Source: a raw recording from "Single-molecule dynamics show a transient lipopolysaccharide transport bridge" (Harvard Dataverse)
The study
The authors film single dye-labelled subunits (LptA to LptE) of the machine that carries LPS from the inner to the outer membrane of bacteria, inferred to be live Escherichia coli, under several inductions and LpxC inhibition.

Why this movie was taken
It is one of many recordings in an arabinose series (labels 0, 1, 5, 15, 30; concentrations unknown). Cells carry arabinose-inducible LptC(G153R), a mutant with disrupted binding to LptA; here the dose label is 30. Yellow to white is labelled LptC, the inner-membrane-anchored subunit (tag and dye unknown). Blue is one inverted phase-contrast still of the cell bodies, taken about 28 s earlier and repeated in every frame, so it cannot change and may be offset. TIRF lights only the cell side next to the coverslip. 150 frames, 0.10 s apart, 0 to 15.2 s, the start of a 51 s recording; no stimulus is recorded. The crop is 30.7 µm wide, 0.080 µm per pixel, smoothed, with static background subtracted and fixed contrast (brightest objects saturate), without bleach or drift correction. Spots may bleach, blink or leave the lit zone; some may be dye on the glass. Brightness and spot counts cannot be compared between movies.

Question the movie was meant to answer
How do labelled LptC molecules move, or not move, in cells induced to make LptC(G153R)?

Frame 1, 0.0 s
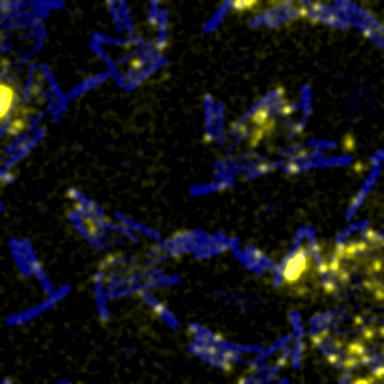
LptC is one part of the machine that moves LPS from where it is made to the cell surface. In *E. coli*, a single helix anchors LptC in the inner membrane beside the LptB2FG ATPase, and its periplasmic domain passes LPS to LptA. From other work, LptA links LptC to LptDE in the outer membrane, forming a protein bridge along which ATP hydrolysis pushes LPS. LptC(G153R) binds LptA poorly, so inducing it should leave more LptC unbridged. A bridged LptC should be held nearly still, whereas a free one, or one only in LptB2FG, should drift in the inner membrane. The movie tests which behaviour dominates, though whether the dye marks mutant or wild-type LptC is not stated.

At the start, many rods carry one or a few discrete LptC spots at poles and along their flanks, over fainter signal that may come from molecules moving during the exposure. Signal is much denser in one crowded group of cells, where single molecules will be hard to separate. The saturated, roughly cell-sized body beside that group is probably a dye-loaded, damaged cell or an aggregate. Two spots lie off any cell outline and may be dye on glass. One frame cannot show mobility.

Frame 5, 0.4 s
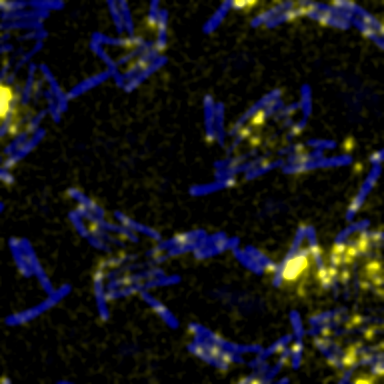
LptC already shows two behaviours within 0.4 s, as expected if some molecules are held in place while others drift in the inner membrane. Some spots barely move, including one at the lower pole of a paired rod and one midway along a short isolated rod. A spot that appears on a rod beside the crowded cells at 0.1 s also stays put through 0.4 s. These molecules could be bridged to the outer membrane by LptA, but slow diffusion or confinement at a pole would look similar so briefly.

Elsewhere, LptC signal redistributes from frame to frame: a broad patch in the central cluster resolves into separate spots, and signal at a neighbouring pole fades. Diffusion probably contributes, but blinking or leaving the lit zone could too, and crowding prevents confident tracking. The two off-cell spots hold still, supporting dye on glass and arguing against stage drift. The saturated body tilts by about 15°; it may be loosely attached, or many fluctuating dyes may change its outline. Either way it says nothing about LptC mobility.

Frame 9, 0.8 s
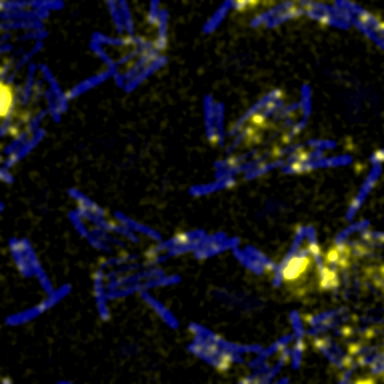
Over 0.8 s a subset of LptC molecules stays held while its neighbours keep redistributing, so the two behaviours now last beyond a couple of frames. The spot that appeared at 0.1 s on the rod beside the saturated body is still in place, and so is a bright one in the central cluster. In other work, single-helix proteins in this membrane diffuse at roughly 0.2 to 0.4 µm²/s and the slower TatA at about 0.13 µm²/s (PMC4276291). LptC alone should resemble the first, and LptC within LptB2FG perhaps the second. Even the slower value would carry a molecule roughly 0.45 µm in 0.4 s, so these molecules are probably slower still. An LptA bridge could hold them, but so could clustering.

In the crowded cells, separate LptC spots give way to a bright spot and a patch. In the central cluster, two spots blur while signal appears at a rod end and on neighbouring rods. Overlapping mobile molecules could explain this without any assembly of LptC. The brighter off-cell spot dims in place, probably by bleaching or blinking, so fading alone is not evidence of movement.

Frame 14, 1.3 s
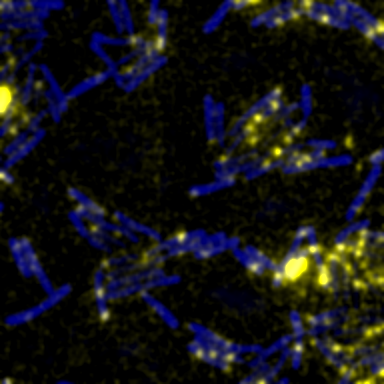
LptC now shows that staying put can be short-lived: some molecules judged held earlier lose their compact signal within about half a second. The bright central-cluster spot stays in place to about 1.0 s, then spreads into a patch that resolves into several weaker spots by 1.3 s. It was therefore perhaps several overlapping LptC molecules, and the earlier reading of it as held was too firm. The spot at the lower pole of the paired rod also fades almost completely, by movement, bleaching or blinking.

The LptC spot on the rod beside the saturated body stays bright and keeps within about 0.4 µm of its starting place, now for about 1.2 s. It is the best candidate so far for an LptA-bridged molecule, though clustering would look the same. Another spot brightens at a rod pole by 1.1 s and stays, probably slowed or confined there. In the crowded cells, signal still rearranges every frame, consistent with mobile LptC but too dense to track.

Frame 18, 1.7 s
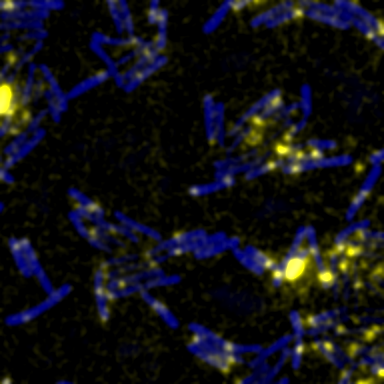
LptC keeps splitting into held and redistributing populations, and the held one turns over within a second or so. The spot partway along the rod beside the saturated body fades nearly in place after 1.3 s. Bleaching or blinking would explain that better than gliding away, so its LptA bridging can be neither confirmed nor excluded. Two other compact spots, at a rod pole and on the chained rods, last to 1.5 s and have largely gone by 1.6 s.

New LptC signal also appears. On the lone rod near the crowded cells, a patch forms by 1.5 s and spreads lengthwise by 1.7 s, as expected if unbridged LptC diffuses in the inner membrane, though a second molecule could contribute. The bright spot at the pole next to the saturated body persists but changes shape, suggesting several molecules confined together.

One off-cell spot dims abruptly while the other brightens in place, so dye photophysics alone can mimic arrivals and departures.

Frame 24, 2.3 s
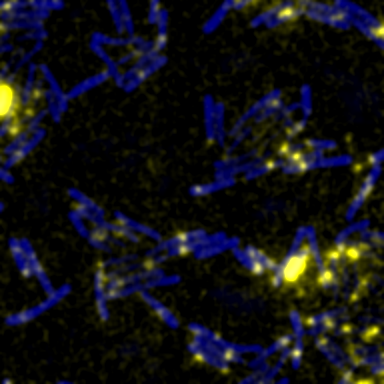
LptC held at a few sites again coexists with LptC that redistributes, and now the contrast appears within one group of cells. At the free pole of the rod below the central cluster, and on a neighbouring rod, two spots keep their positions for the full 0.6 s, as LptA-bridged molecules should; polar confinement could equally explain the first. A spot further along the first rod stays put to 1.9 s, then is gone by 2.0 s, probably bleached, blinked or released.

On the lone rod near the crowded cells, LptC signal shifts along the long axis by up to about 1 µm, compacting by 2.2 s and smearing again. This supports diffusion in the inner membrane, although several molecules could share that rod.

The bright pole spot beside the saturated body drops sharply between 2.0 and 2.1 s, leaving weaker signal there. That fits several LptC molecules losing some dyes or members, rather than one steadily bridged molecule.

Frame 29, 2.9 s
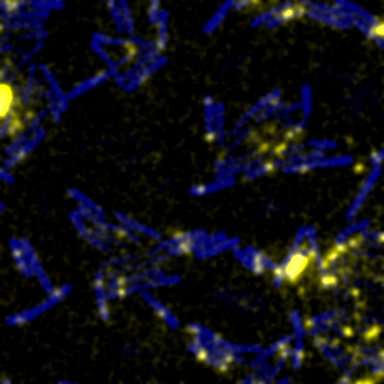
LptC keeps its two behaviours, but one molecule that seemed held now creeps. The spot near the free pole of the rod below the central cluster shifts about 0.5 µm inward by 2.6 s and settles there. Slow diffusion of LptC, alone or within LptB2FG, would do this; a fixed LptA bridge would not. The spot on the neighbouring rod stays within about 0.3 µm, now for over 1.2 s, and remains a better candidate for bridging. On the short isolated rod, a spot visible since about 1.7 s has moved some 0.7 µm along the long axis, as unbridged LptC should.

Two poles light up again. The lower pole of the paired rod brightens from 2.5 s, and the pole beside the saturated body, which had dropped, is near its earlier brightness by 2.6 s. Returning dyes, arriving LptC or movement into the lit zone could each explain this, so those losses need not have been permanent.

Above the free pole, three bright LptC spots weaken by 2.6 s and give way to dimmer, scattered signal, probably mobile molecules dispersing. On the lone rod near the crowded cells, the lengthwise smear is nearly gone by 2.8 s.

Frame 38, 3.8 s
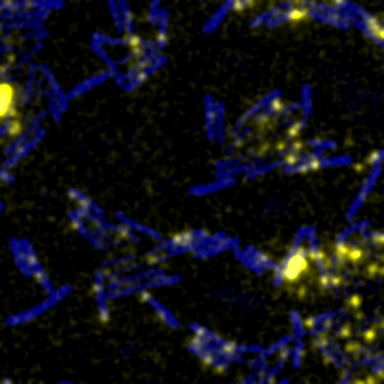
LptC retention keeps ending at individual sites, so any hold on these molecules looks temporary or is cut short by the dye. The spot near the free pole of the rod below the central cluster stays at its shifted position, weakens from 3.4 s and is gone by 3.6 s, about 2 s after it appeared. On the neighbouring rod, the spot held there to 3.0 s fades and is lost by 3.5 s. Neither leaves a clear path, so blinking, bleaching or fast release could have ended them. At the lower pole of the paired rod, LptC shifts about 0.4 µm inward before it too is gone by 3.8 s.

On the short isolated rod, the moving LptC spot has covered about 1.2 µm by 3.2 s, then stays within about 0.5 µm, well away from the pole. A mobile molecule captured by LptA would look like this, though slower diffusion is not excluded.

Among the crowded cells, one compact LptC spot shifts steadily by about 0.7 µm over 0.9 s, although successive molecules could mimic it. Nearby, a spot at a rod end on the edge of the crowded cells stays almost fixed throughout. That fits LptA bridging, clustering or polar confinement, and shows that the shifting spot is not stage drift.

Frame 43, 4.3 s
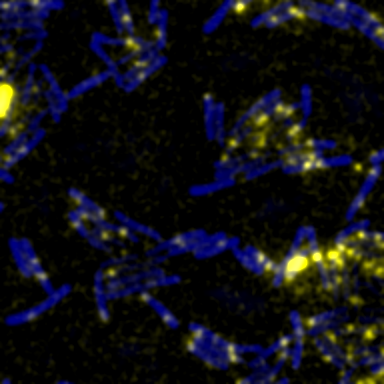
LptC keeps exchanging between held and redistributing signal, and one rod now shows how easily separate molecules can look like motion. On the lone rod near the crowded cells, signal stays at the upper pole through 4.2 s, then weakens as a spot appears about 1 µm down the rod at 4.3 s. Even at 0.4 µm²/s, the faster published value for a single-helix inner-membrane protein (PMC4276291), LptC would typically move only 0.3 to 0.4 µm per frame, so this was probably one molecule dimming and another appearing. The fainter mid-rod smear that emerges by 4.0 s still fits mobile, unbridged LptC. Some earlier shifts on this rod could likewise be successive molecules.

Among the crowded cells, a bright LptC spot holds position to 4.1 s, weakens, and is gone by 4.3 s, while bright signal appears nearby. Beside the saturated body, a spot sharpens and stays put from 4.0 s; LptA bridging could hold it, but so could clustering, and dye shed from that body is possible.

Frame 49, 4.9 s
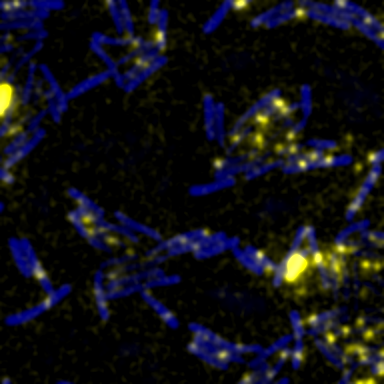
LptC shows both behaviours in one small area, and one rod may have caught it switching between them. On the isolated rod above the crowded cells, signal condenses into a compact spot toward the lower end by 4.5 s and stays within about 0.3 µm through 4.8 s, then blurs lengthwise at 4.9 s. A molecule briefly slowed and then freed in the inner membrane would look like this. However, free diffusion at 0.1 to 0.4 µm²/s would typically cover only about 0.25 to 0.5 µm along the rod in that time, so an LptA bridge is not required, and a second molecule could add to the smear. On the short isolated rod, the LptC spot that moved earlier still sits mid-rod through 4.9 s, so its slow phase now exceeds 1.5 s and is harder to explain by chance.

Beside the saturated body, the spot already in place at 4.0 s remains fixed for about 0.9 s, although its brightness and outline fluctuate. LptC on the neighbouring cells breaks from one bright patch into several shifting spots by 4.6 s and dims by 4.9 s. This contrast argues for local immobilisation, but aggregation or shed dye still rivals LptA bridging.

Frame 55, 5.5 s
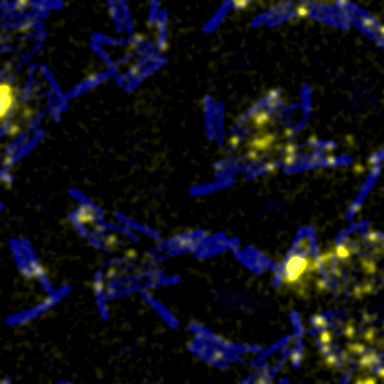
LptC retention ends at two well-followed sites, so holding outlasts many neighbours but is often not permanent. The spot beside the saturated body keeps its place to about 5.2 s, edges along by 5.4 s, about 1.4 s in all, then loses its compact signal by 5.5 s, leaving a faint streak toward a neighbouring rod end. That rod end has carried LptC signal in every frame since the start and brightens through 5.5 s, so the streak is not evidence that LptC travelled between them; bleaching or blinking is likelier. On the short isolated rod, the LptC spot that had stopped mid-rod is lost by 5.2 s after about 1.8 s there, without a traceable path.

The constantly lit rod end could be an LptC cluster, a stuck aggregate, or a pole that molecules keep visiting; one bridged LptC is only one option.

On the isolated rod above the crowded cells, LptC signal re-compacts near the lower end by 5.2 s and remains there, so my suggestion that a molecule was freed at 4.9 s now looks too strong. Among the crowded cells, one bright spot creeps about 0.4 µm in 0.6 s, fitting slow membrane diffusion rather than a fixed bridge. An off-cell spot flares at 5.1 to 5.2 s without moving, showing again that dye brightness alone can mimic binding.

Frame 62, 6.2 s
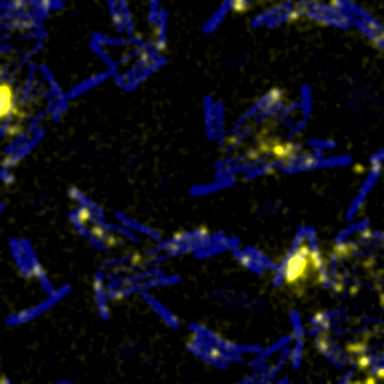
LptC retention ends at some sites while others stay occupied or settle anew, so the held population keeps turning over. On the isolated rod above the crowded cells, the spot that re-compacted near the lower end fades at 5.6 s and is gone by 5.7 s with no visible path along the rod; bleaching or blinking is likelier than release. The rod end near the saturated body stays fixed and bright to 6.1 s, then dims at 6.2 s but is not lost. With more than 6 s of unbroken signal, it outlasts every other followed site on a cell. A group of LptC molecules, a cluster or an aggregate that loses part of its signal fits this better than one bridged molecule.

In the central cluster, one bright LptC spot fades after 6.0 s as another appears about 1 µm away at 6.1 s and brightens in place. That is too far for typical inner-membrane diffusion in one frame, so these are probably different molecules.

Beside the saturated body, signal gathers along the adjacent rod from 5.9 s and stays elongated. Several LptC molecules could be there, but dye shed from that body remains a rival.

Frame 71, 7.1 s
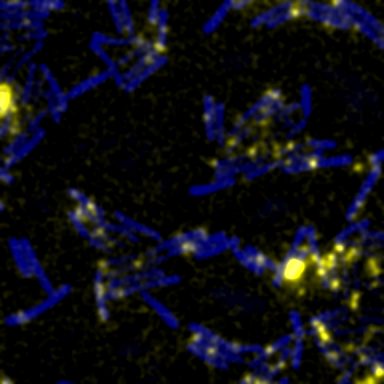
LptC turns over at the held sites again, and one rod end is occupied for a second time. In the central cluster, the spot present since 6.1 s stays within about 0.3 µm to 6.9 s, then loses its compact signal by 7.1 s without a traceable path. At the upper pole of the same cluster, a second LptC spot becomes very bright from 6.3 s, holds almost still and drops sharply by 7.0 s. LptA bridging, clustering or, for the second, polar confinement could have held them, and bleaching or blinking could have ended them. On the isolated rod above the crowded cells, LptC signal returns near the lower end by 6.7 s, lingers to 6.9 s and weakens by 7.1 s. This is where signal was lost at 5.7 s, so the pole may confine LptC, or the same dye may have recovered from a dark state.

Beside the saturated body, elongated signal on the adjacent rod resolves into separate spots by 6.5 s, and more spots then appear on neighbouring crowded cells. Membrane-anchored LptC cannot diffuse between cells, so this probably reflects separate molecules becoming visible, although shed dye remains possible.

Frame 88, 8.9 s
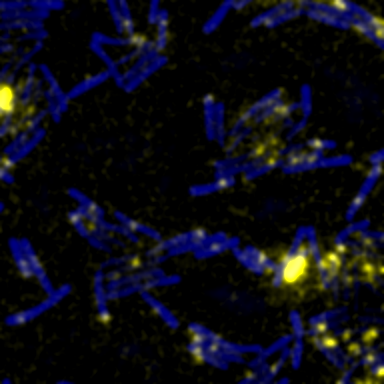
LptC is again held at a few sites while other signal rearranges around them, and the clearest contrast lies among the crowded cells. Beside the saturated body, a bright LptC spot is present by 7.8 s, stays within about 0.2 µm through 8.6 s, then dims into a broader patch by 8.9 s. Neighbouring spots change throughout, so something local probably holds it: an LptA bridge, clustering, or aggregated dye. Its broadening could mean that several molecules dispersed.

On the chained rods, LptC stays within about 0.4 µm from 7.8 to 8.9 s but dims by 8.1 s, brightens again from 8.3 to 8.6 s and then weakens. Bridging could keep it there, yet the return of brightness points to blinking, movement in and out of the lit zone, or more than one molecule. On a rod at the edge of the cell group beyond that chain, signal strung along its length at 7.1 s is reduced to a spot at its lower pole, in place from 8.0 s. Mobile LptC may be confined there, although bleaching along the rod could leave the same pattern.

An off-cell spot beside the central cluster, fixed until 8.6 s, is gone by 8.9 s, so a stationary spot that vanishes need not be LptC released from a bridge.

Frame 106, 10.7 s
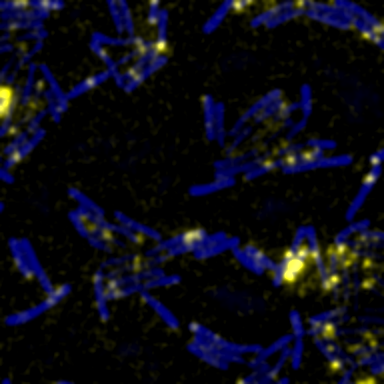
LptC gives its clearest contrast so far between a molecule moving along a rod and one held at a pole. On the isolated rod above the crowded cells, a spot shifts toward the lower end in similar steps, covering about 1.1 µm from 8.9 to 9.8 s, then is gone by 10.1 s. A single-helix protein diffusing at 0.2 to 0.4 µm²/s, as in other work (PMC4276291), would typically cover 0.6 to 0.9 µm along a rod in that time, so unbridged LptC could do this; successive molecules remain possible. Nearer the other end of the same rod, a second LptC spot shifts by less than 1 µm over longer and flares at 9.8 and 10.7 s.

At the lower pole of the rod beyond the chain, by contrast, LptC stays within about 0.4 µm from 8.0 s to about 10.1 s, then fades in place. An LptA bridge or polar confinement could hold it, with bleaching ending the signal. The chained-rod candidate for bridging loses its compact signal by 9.2 s; a broader spot nearby brightens from 10.1 s, perhaps several molecules.

The saturated body shrinks while discrete spots emerge around it by 10.7 s. They could be shed dye, or LptC previously hidden by its glare.

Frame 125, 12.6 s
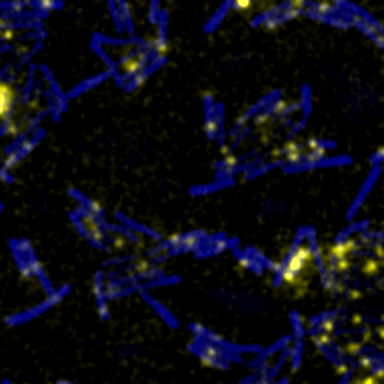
LptC repeats its hold-and-turnover cycle at a new site, while a patch noted earlier breaks up. In the cell group below the saturated body, on the far side from the crowded cells, a spot absent at 11.0 s appears by 11.3 s. It stays within about 0.2 µm through 12.3 s, then weakens in place by 12.6 s. LptA bridging could hold it, but so could clustering, and its dimming suggests bleaching at least as much as release.

On the chained rods, the broad bright patch dims from 11.3 s and leaves weaker spots strung along the chain, fitting several LptC molecules dispersing, though bleaching contributes. On the paired rods of the central cluster, the pole spot fades after 12.3 s as another appears over 2 µm away, too far for typical diffusion, so these are probably separate molecules.

The saturated body narrows and resolves into discrete peaks by 12.6 s, suggesting a bleaching dye-rich aggregate or cell rather than normal LptC behaviour.

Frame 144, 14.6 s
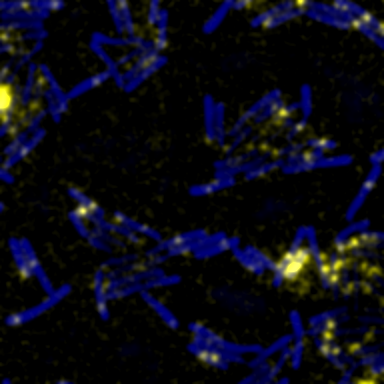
LptC again both shifts along rods and settles at sites, and a pole may be where a mobile molecule slows. On the paired rods of the central cluster, the spot that appeared at 12.6 s shifts about 1 µm toward the lower pole by 14.0 s, flares near there at 14.3 s, then nearly fades. Unbridged LptC diffusing in the inner membrane and then confined by the pole would look like this, although a second molecule could explain the flare.

On the rod below that cluster, LptC near the free pole is replaced by a spot about 1 µm inward by 13.7 s, which then stays within about 0.5 µm to 14.6 s. Transient capture by LptA is possible, but slow diffusion would suffice.

The saturated body alternates between separate peaks and a broader, brighter shape, refilling at 14.6 s. Progressive bleaching, as I suggested, therefore cannot be the whole story; many fluctuating or moving dyes, perhaps in one heavily labelled cell, fit better.

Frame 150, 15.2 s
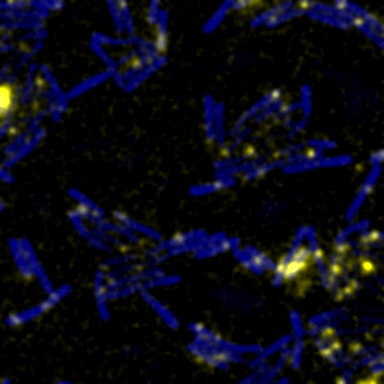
LptC ends this stretch still divided between held and redistributing molecules. On the isolated rod above the crowded cells, a mid-rod spot drifts no more than about 0.4 µm, away from either pole, so polar confinement cannot explain it. An LptA bridge could, but slow diffusion over 0.6 s is not excluded.

Among the crowded cells, LptC signal gathers into a compact spot that barely moves from 14.8 s yet brightens to near saturation by 15.2 s. Several molecules clustering there, or one slowing or moving deeper into the lit zone, would fit better than one steadily bridged LptC. In the central cluster, a spot held to 14.9 s fades by 15.0 s, and another lights a pole about 1.6 µm away by 15.2 s, too far for typical diffusion.

Over 15 s, the movie shows mobile-looking and briefly held LptC, while one rod end near the saturated body stayed lit throughout. Blinking, bleaching, crowding and the lack of a comparison within the movie leave the effect of LptC(G153R) on bridging unresolved.

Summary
LptC is anchored in the inner membrane beside LptB2FG and hands LPS to LptA. From other work, LptA links it to LptDE in the outer membrane, so a bridged LptC should hardly move, whereas an unbridged one should drift. LptC(G153R) binds LptA poorly and should favour drifting.

From the first second, some LptC spots stayed put while others rearranged. Most held spots lasted roughly 0.5 to 3 s: one beside the saturated body from 4.0 to 5.4 s, another at a rod pole from 8.0 to about 10.1 s. One rod end near the saturated body stayed lit for all 15 s. Lengthwise shifts included about 1.2 µm on a short isolated rod from 1.7 to 3.2 s, 0.7 µm among crowded cells by 3.8 s, 1.1 µm on an isolated rod from 8.9 to 9.8 s, and about 1.2 µm on a paired rod from 12.6 to 14.0 s. These fit the 0.2 to 0.4 µm²/s reported for a single-helix inner-membrane protein (PMC4276291).

Most held spots were lost without a visible path. Signal over the cells outside the saturated bodies fell only by about a third in 15 s, and an off-cell spot lasted over 8 s, vanished, then reappeared in place at 13.3 s. Blinking, leaving the lit zone or starting to move are therefore at least as likely as bleaching, although molecules entering from the unlit side could hide some bleaching. Held and redistributing signal still coexisted at 15.2 s.

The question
The movie answers the question partly. Labelled LptC appears both mobile and briefly held in these cells. The most informative track is on the short isolated rod: LptC moved for about 1.5 s, then stayed within about 0.5 µm, away from the poles, from 3.2 to 5.0 s. The stepwise shift at 8.9 to 9.8 s supports movement, and the spots at 4.0 to 5.4 s and 8.0 to 10.1 s support holding, though dye shed from the saturated body could explain the first and polar confinement the second.

The movie does not show whether G153R weakens bridging. Two uninduced recordings of the same series show a similar mix, with average spot displacements within about 15% of those here, so neither behaviour can be credited to the mutant. That comparison is coarse, because crowding mixes neighbouring molecules. The dye may mark mutant or wild-type LptC, holding could be clustering, and movement could be successive molecules.

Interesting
1. LptC signal recurs at some poles. The lower pole of the rod beyond the chain is bright at 1.1 to 1.5 s, briefly at 3.9 s and from 8.0 to 10.1 s; the paired rod's lower pole is lit at 0 to 0.8 s, again at 2.5 to 3.4 s and around 14 s. Poles may confine or capture LptC; alternatively one dye blinks, or curved membrane projects more signal there. Confidence is low to moderate. Test by mapping localisations against simulated diffusion in a rod and an unrelated inner-membrane protein.

2. LptC signal is far denser in the crowded cells than in nearby rods. Uneven arabinose induction could cause this if the labelled copy is the induced one, as could uneven labelling or cell overlap. The difference is clear, its cause uncertain. Test with a co-induced reporter and dye-only controls.

3. The saturated body beside the crowded cells loses bright area and shows separate peaks by 12.6 s, then partly refills; the one at the field's edge shrinks but stays compact. They could be damaged, dye-filled cells or aggregates. Confidence is low. Test with a viability stain and unlabelled-tag cells.

